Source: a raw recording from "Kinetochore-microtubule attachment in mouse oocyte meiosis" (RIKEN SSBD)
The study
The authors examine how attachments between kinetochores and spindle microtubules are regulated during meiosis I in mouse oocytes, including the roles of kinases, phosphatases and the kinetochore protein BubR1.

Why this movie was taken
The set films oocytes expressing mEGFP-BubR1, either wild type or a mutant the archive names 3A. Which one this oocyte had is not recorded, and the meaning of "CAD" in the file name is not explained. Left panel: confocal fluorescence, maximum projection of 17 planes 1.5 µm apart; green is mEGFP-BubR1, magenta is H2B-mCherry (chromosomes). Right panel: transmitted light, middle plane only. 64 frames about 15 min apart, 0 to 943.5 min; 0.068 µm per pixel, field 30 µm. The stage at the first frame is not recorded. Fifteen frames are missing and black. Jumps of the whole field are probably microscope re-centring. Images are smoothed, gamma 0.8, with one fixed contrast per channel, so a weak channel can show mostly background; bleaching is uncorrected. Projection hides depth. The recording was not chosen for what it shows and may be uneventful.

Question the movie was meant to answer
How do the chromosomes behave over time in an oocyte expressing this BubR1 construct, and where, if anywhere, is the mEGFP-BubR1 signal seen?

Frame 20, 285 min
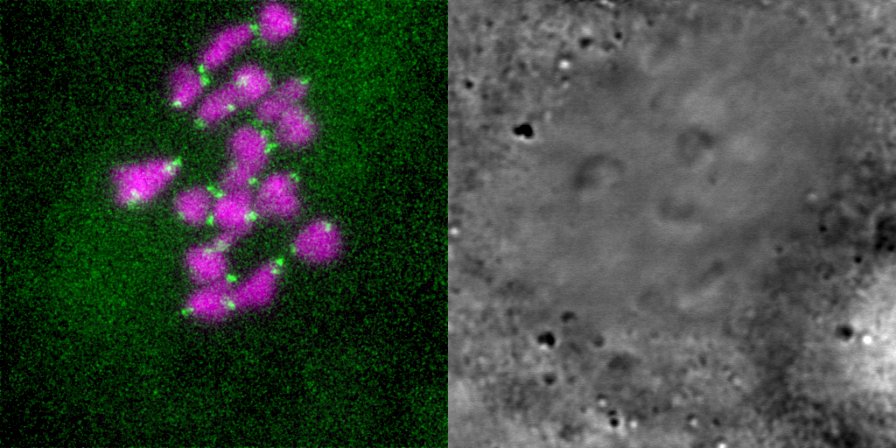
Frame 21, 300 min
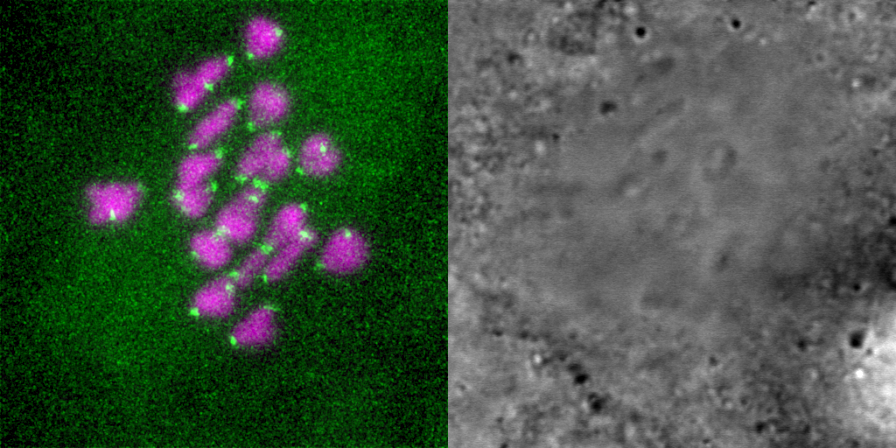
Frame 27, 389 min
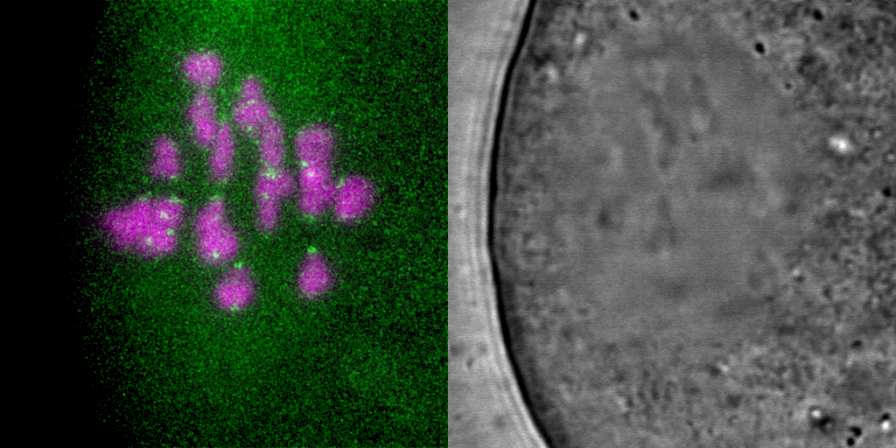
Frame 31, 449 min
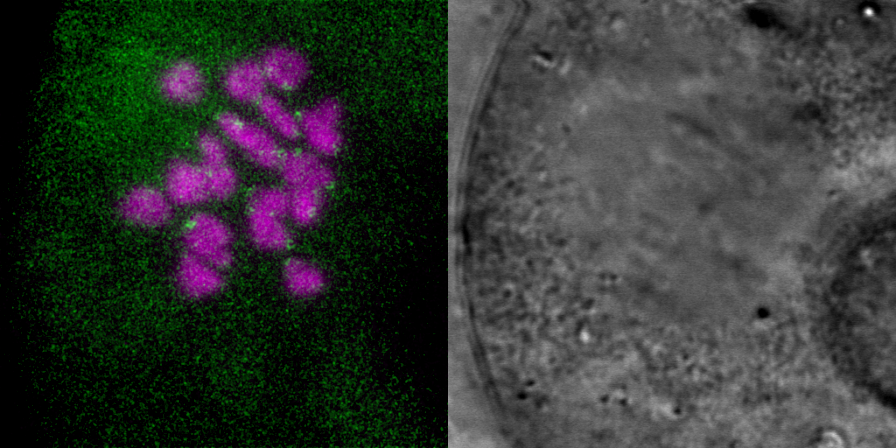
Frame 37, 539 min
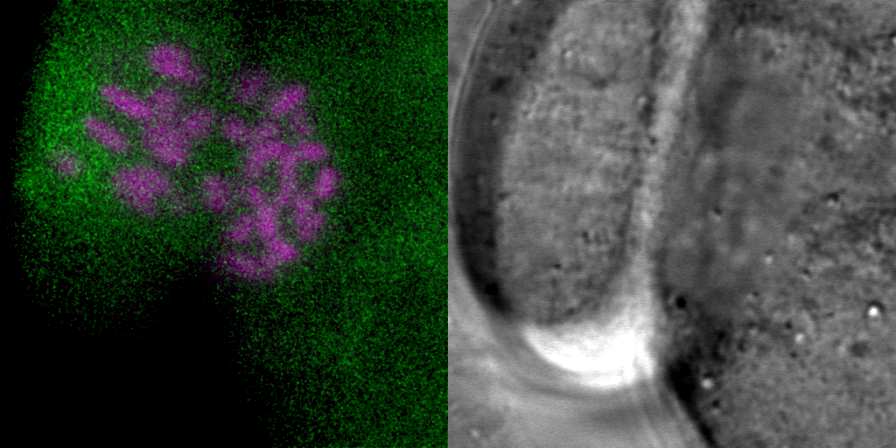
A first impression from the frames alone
The bivalent axis turns in one sense, from parallel to the cortex to perpendicular, while the layout of the group barely turns. Seen: the rods lie on one diagonal at 300-314 min, nearly parallel to the cortex at 374-404 min, and on the opposite diagonal at 449 min. At 509 min a plate lies roughly parallel to the cortex, so the spindle axis then points toward it. The successive turns fit one direction and sum to well over 90 degrees. Over the same period the outlying bivalents stay on much the same sides of the group, including one on the cortical side. Inference: a rigid in-plane roll of the oocyte should have carried the outliers round with the rods. The spindle may instead have turned inside a slower-moving set of chromosomes, or bivalents may have been re-sorted onto a new axis. Repeated re-orientation could help explain why congression was so late. Missing frames, exchange of outliers and turning in depth weaken this.

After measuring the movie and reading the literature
Oocyte spindle swings relative to nearby cell edge
In this one mouse egg cell the direction of the division spindle swung from parallel to steeply angled to the nearby cell edge before the first division, but whether the chromosomes kept their places while it turned cannot be told here; one fast step in one of three other cells suggests that this can happen.

In meiosis I each bivalent (a pair of homologous chromosomes) is stretched between the spindle poles, so rod-shaped bivalents report spindle direction. The first reader saw this direction turn one way while the layout of the group barely turned.

The second half is not established. Of six turning steps examined in this movie, only three give a layout rotation that beats a mirror-image null: one shows the layout turning at least as far as the rods (28->30), and two show lags of 9° or less and 14°. In 24 quiet steps across four movies layout and axis differ with SD 10.5°, up to 30°. Rigid 3D rotation of simulated bivalents gives a lag like the larger one in 46 of 356 resolved cases. So error or projection could produce both lags.

The first half holds. The H2B axis goes from 46° at 300-314 min to 92-94° at 374-404 min and 142-163° at 434-479 min. Transmitted-light streaks and diffuse green haze, which I take to be spindle, take the same course until 464 min. Projection cannot easily mimic a turn that a single-plane transmitted-light image also shows, but true 3D angles are unknown. At 374-404 min the axis is about parallel to the nearest cortex; at 434 min it is about 67° from it by H2B (40-50° by haze), although the direction to the cortex changed by only 2°. A rigid roll of the cell would keep that relation. The turn is therefore probably of the spindle within the cell, in 1 of 1 oocyte where I tested it. The decisive step spans a missing frame.

In other oocytes, 2 of 3 show a large axis turn before anaphase. In L4 the layout turns with the rods. In L11 one 15-min step has all three readouts turning 60-79° and the layout 3°; 3 of 99 rigid simulations did this. The step before is unresolved. A formed plate disperses there and the haze becomes rounder, which would fit passing loss of bipolarity. This is one event, with unlabelled poles and an unknown construct.

Seen: an axis turn relative to the cortex. Untested: forces, BubR1, any link to late congression. Perpendicular meiosis I spindles at anaphase are known (PMC6168559), as are unstable spindles (PMC7253481) and single bivalents turning (PMC6063951). The source abstract is silent; its full text was unavailable. What may be new is re-orientation against a fixed layout, resting on one L11 step. The test is 3D tracking of kinetochore pairs in the original stacks, L11 first.

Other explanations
1) Whole-oocyte roll as sole cause, 0.1: against, test (b); for, the decisive step spans a missing frame and the cortex is seen in one plane only. 2) Rigid spindle turn carrying all chromosomes, 0.45 for this movie: for, layout +63 or +33 at the largest step, co-rotation in L4, the small lags lie within error; against, 31->32 (layout 0, 13% of rigid simulations). 3) Bivalents re-sorted onto a new axis, or the spindle turning within slower chromosomes, 0.4 here: for, 31->32 and, by analogy, L11; against, 28->30 and the noise. 4) Transient loss of bipolarity: compatible with 3, 0.3 in L11, where a plate disperses and haze elongation falls 0.37 to 0.18; in this movie haze elongation does not collapse. 5) Out-of-plane turning: contributes an unknown amount; in simulation a 79° projected turn gave layout within 6° in 3 of 99 resolved cases, so it is unlikely alone for L11 but open here. 6) Display or segmentation artefact for the axis turn, <0.03.

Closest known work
Nearest: PMC6168559 (opened in passages): in mouse meiosis I most spindles are perpendicular to the cortex at anaphase onset, migration is pole-first, and a parallel spindle that rotates after anaphase onset is described as contested. Same: meiosis I, end orientation. Left as new: a parallel-to-steep turn before anaphase in 1 oocyte. PMC7253481 (opened in passages): spindles scored for stable bipolarity without collapse; relevant to L11, no re-orientation against layout in the passages. PMC6063951 (opened in passages): single bivalents rotate relative to the spindle axis, not a group. PMC8448345 (opened in passages): parallel-to-perpendicular rotation, but in meiosis II. PMC6959240 (opened in passages): migration model includes rotation of a rigid spindle. PMC12457643 (opened in passages): 3D spindle axis, no such turn in passages. PMC3587830 could not be opened.

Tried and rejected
Rejected: my earlier sum of rods about +100° versus layout about +27°, because per-step error is about 10° and the large step is ambiguous. Ellipse fits fail at frame 28. Point patterns split bivalents and do not beat mirror nulls at gaps. Raw image correlation is biased by the outline. Cortex fits at frames 21, 22 and 34 are unusable. Multi-frame comparisons 22->25, 21->25, 31->33, 30->33 are inconclusive. The late H2B turn (464-509 min) is not matched by streaks and has little coherence.

